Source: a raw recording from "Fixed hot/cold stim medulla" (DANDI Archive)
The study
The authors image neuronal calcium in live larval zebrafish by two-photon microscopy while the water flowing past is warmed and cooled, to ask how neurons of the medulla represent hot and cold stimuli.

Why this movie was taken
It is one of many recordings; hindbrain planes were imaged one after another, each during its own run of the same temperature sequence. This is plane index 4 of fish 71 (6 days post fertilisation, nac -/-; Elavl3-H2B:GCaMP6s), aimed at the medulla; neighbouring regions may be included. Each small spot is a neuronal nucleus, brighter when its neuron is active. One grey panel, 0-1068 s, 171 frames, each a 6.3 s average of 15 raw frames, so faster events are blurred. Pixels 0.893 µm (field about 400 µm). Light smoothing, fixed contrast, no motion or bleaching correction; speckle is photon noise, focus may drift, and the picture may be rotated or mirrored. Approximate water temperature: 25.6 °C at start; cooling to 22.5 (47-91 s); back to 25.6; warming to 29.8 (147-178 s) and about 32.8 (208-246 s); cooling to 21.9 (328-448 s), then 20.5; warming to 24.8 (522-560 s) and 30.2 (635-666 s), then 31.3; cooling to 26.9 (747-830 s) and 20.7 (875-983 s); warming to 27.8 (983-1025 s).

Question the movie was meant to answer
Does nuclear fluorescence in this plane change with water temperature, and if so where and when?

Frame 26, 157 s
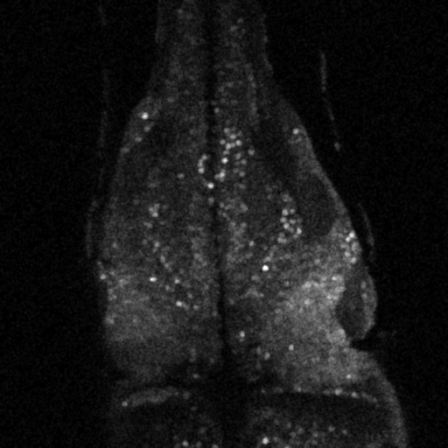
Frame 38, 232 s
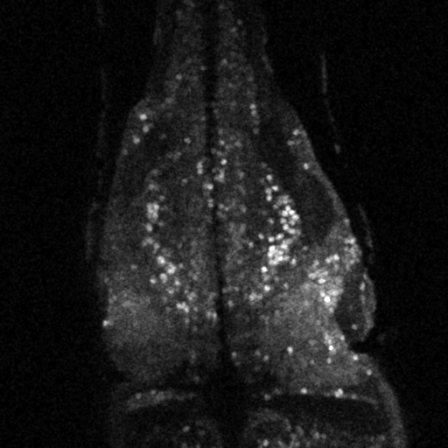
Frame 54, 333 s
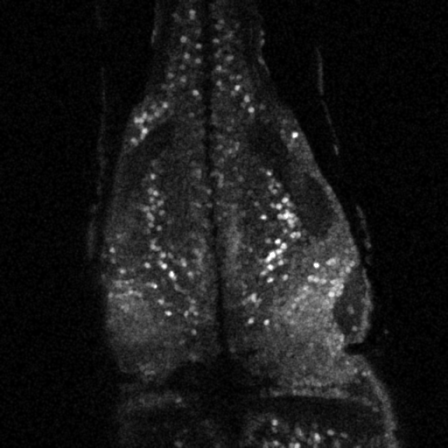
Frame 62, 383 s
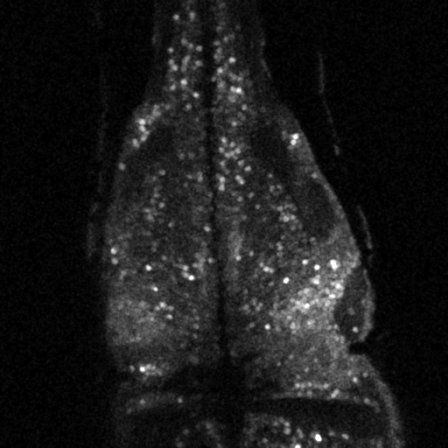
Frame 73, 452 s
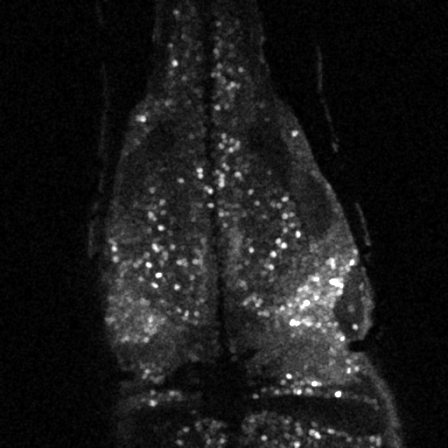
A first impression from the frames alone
The same sparse chain of single neurons returns in all three coolings. Seen: the close-ups at 57-88, 452-515 and 911-942 s show about five or six isolated nuclei in nearly the same relative positions, like beads on an arc. The chain is much weaker at 383-396 and 854 s, at intermediate temperature. The notes matched the anatomy and populations; here the match appears to be cell by cell. Inference: a small, fixed cold ensemble interleaved with a denser warm population, rather than random recruitment. The plane cycles with temperature, so the chain may partly reflect a recurring depth.

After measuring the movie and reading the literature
Same cold-phase neurons return, but focus shifts too
In one zebrafish larva the same six hindbrain nuclei reappear in all three coolings, but the picture also appears to change depth when the water switches between cooling and warming, and only two of the six are clearly brighter in cold than in mild water when closely matched pictures are compared.

The limits come first. This is one plane in one fish, with no z-stack, so axial movement cannot be measured. The second mild period is poorly matched in anatomy to the coolings. The exact cells cannot be tested in the other movies.

The pattern itself is real: 6 of 6 beads appear in 3 of 3 coolings. Arc images correlate at 0.92-0.94, and 7-10 of 12 bright spots coincide, against at most 4 after random shifts. It is not special to the arc; other regions repeat at 0.80-0.92. In other movies repetition is good in three of five and weak in both fish 76 planes.

The chain is not simply a cold ensemble. Dim anatomy alternates with the cooling or warming phase, largely independently of temperature. At frames 83-84, at 20.7 C, three beads lose half or more of their brightness, 36 of 300 nuclei dim and 14 brighten together, and the anatomy jumps. A shift of the imaged layer is the best inference, so part of the sparse cold chain and dense warm population probably lies at different depths. Its cause is untested. Only this switch is cleanly abrupt; others are graded, borderline or mixed with the global event. Temperature-linked z-drift imitating activity has been described in larval zebrafish (PMC8996001).

The decisive test compared cold with mild frames only where anatomy matched as well as it does between coolings. In 127 such pairs, bead (285,244) was brighter in cold in 127 and (299,232) in 125; the other four managed 56-102. Both tuned nuclei are among 8 of 300 meeting a stricter three-cooling criterion, against a null 95th percentile of 5. Pairs share frames and draw on two mild periods, so the evidence is strong for these two spots but not a population estimate.

Evidence against: both positions are fairly bright at about 25 C in the warming state, (299,232) as bright as in cold; all six are bright again at 30-32 C; and slow anatomical change accompanies the third cooling. A second nucleus at another depth could explain the first two. Response to flow, cooling direction or movement rather than temperature is not excluded.

Processing matters. The 6.3 s averages can blend two depths or hide fast decay, and no motion correction was applied to the movie, so the excerpt could have produced part of the apparent on/off contrast. It would not readily produce the two-cell difference in matched frames. What remains new is small: two of six nuclei are brighter in cold than in mild water beyond a focal-state confound. No source paper was found.

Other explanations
Rival 1: fixed cold-only ensemble of all six (about 7%). For: recurrence 3 of 3. Against: only 2 of 6 separate cleanly in matched pairs; all six positions have local maxima and are bright at 30-32 C in the same broad state, though that match is poorer (local r 0.87-0.92).
Rival 2: recurring depth only, no cold response (about 17%). For: state changes; one mild period unmatched; slow anatomical drift during the third cooling (0.993->0.980); both tuned positions are bright at about 25 C in the warming state. Against: 127/127 and 125/127 strict pairs; frames 133-140 match cold epochs locally at 0.95-0.96 versus 0.96-0.97 between coolings, yet (285,244) is 19 v about 150.
Rival 3: the one-frame drop at 83->84 is neural decay, not movement (about 10% for that event). For: 6.3 s averages can contain a real decay. Against: simultaneous gains, altered dim anatomy, little logged temperature change.
Rival 4: random recruitment, noise or bleaching (<1%): overlap 7-10 v null maximum 4.

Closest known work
Nearest: PMC8996001 (relevant passages opened), larval zebrafish two-photon imaging of pretectum and hindbrain under gradual cooling. Same: temperature-linked z-drift, attributed to an aluminium stage (3.45 um per C) and possibly swelling, with a warning that it may mimic changed firing; also a calcium surge on cooling. Different: anaesthesia and vision; here the state follows flow phase and individual nuclei are compared over three coolings. What is left as new: two nuclei in one fish that remain cold-brighter after matching, a modest descriptive addition.
PMC7318612 (passages opened): axial shifts of microns cause false signals in mouse imaging, correctable with a reference volume.
PMC13121368 (passages opened): CaMPARI2 activity mapping to sound; cites preoptic thermal navigation only.
PMC4123881 (abstract only): dorsal-horn neurons mapped by skin stimulus in mouse.

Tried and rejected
In-plane drift alone: registered (mostly within 4 px, up to about 8 in the sampled frames), chain remains. Random recruitment: rejected. Uniquely reliable chain: rejected. Hand-picked warm positions in a check were partly off-centre and not used. Peak script printed nothing, rerun as 18. Regression within the cooling state gave cold terms for several beads but also hot terms, with collinear drift; no weight placed on it. Claim of matched tuning in all three episodes: withdrawn, because the second mild period is not depth-matched. Claim that every switch is abrupt: rejected. Of the switches, 83->84 is clear; 158->159 (46 losses, 10 gains) is confounded by decay of the global event; 17->18 has 12 losses (below the 95th percentile of 15) and 11 gains (above 10); 43-46 and 122-124 are graded. Population U-shape: rejected.

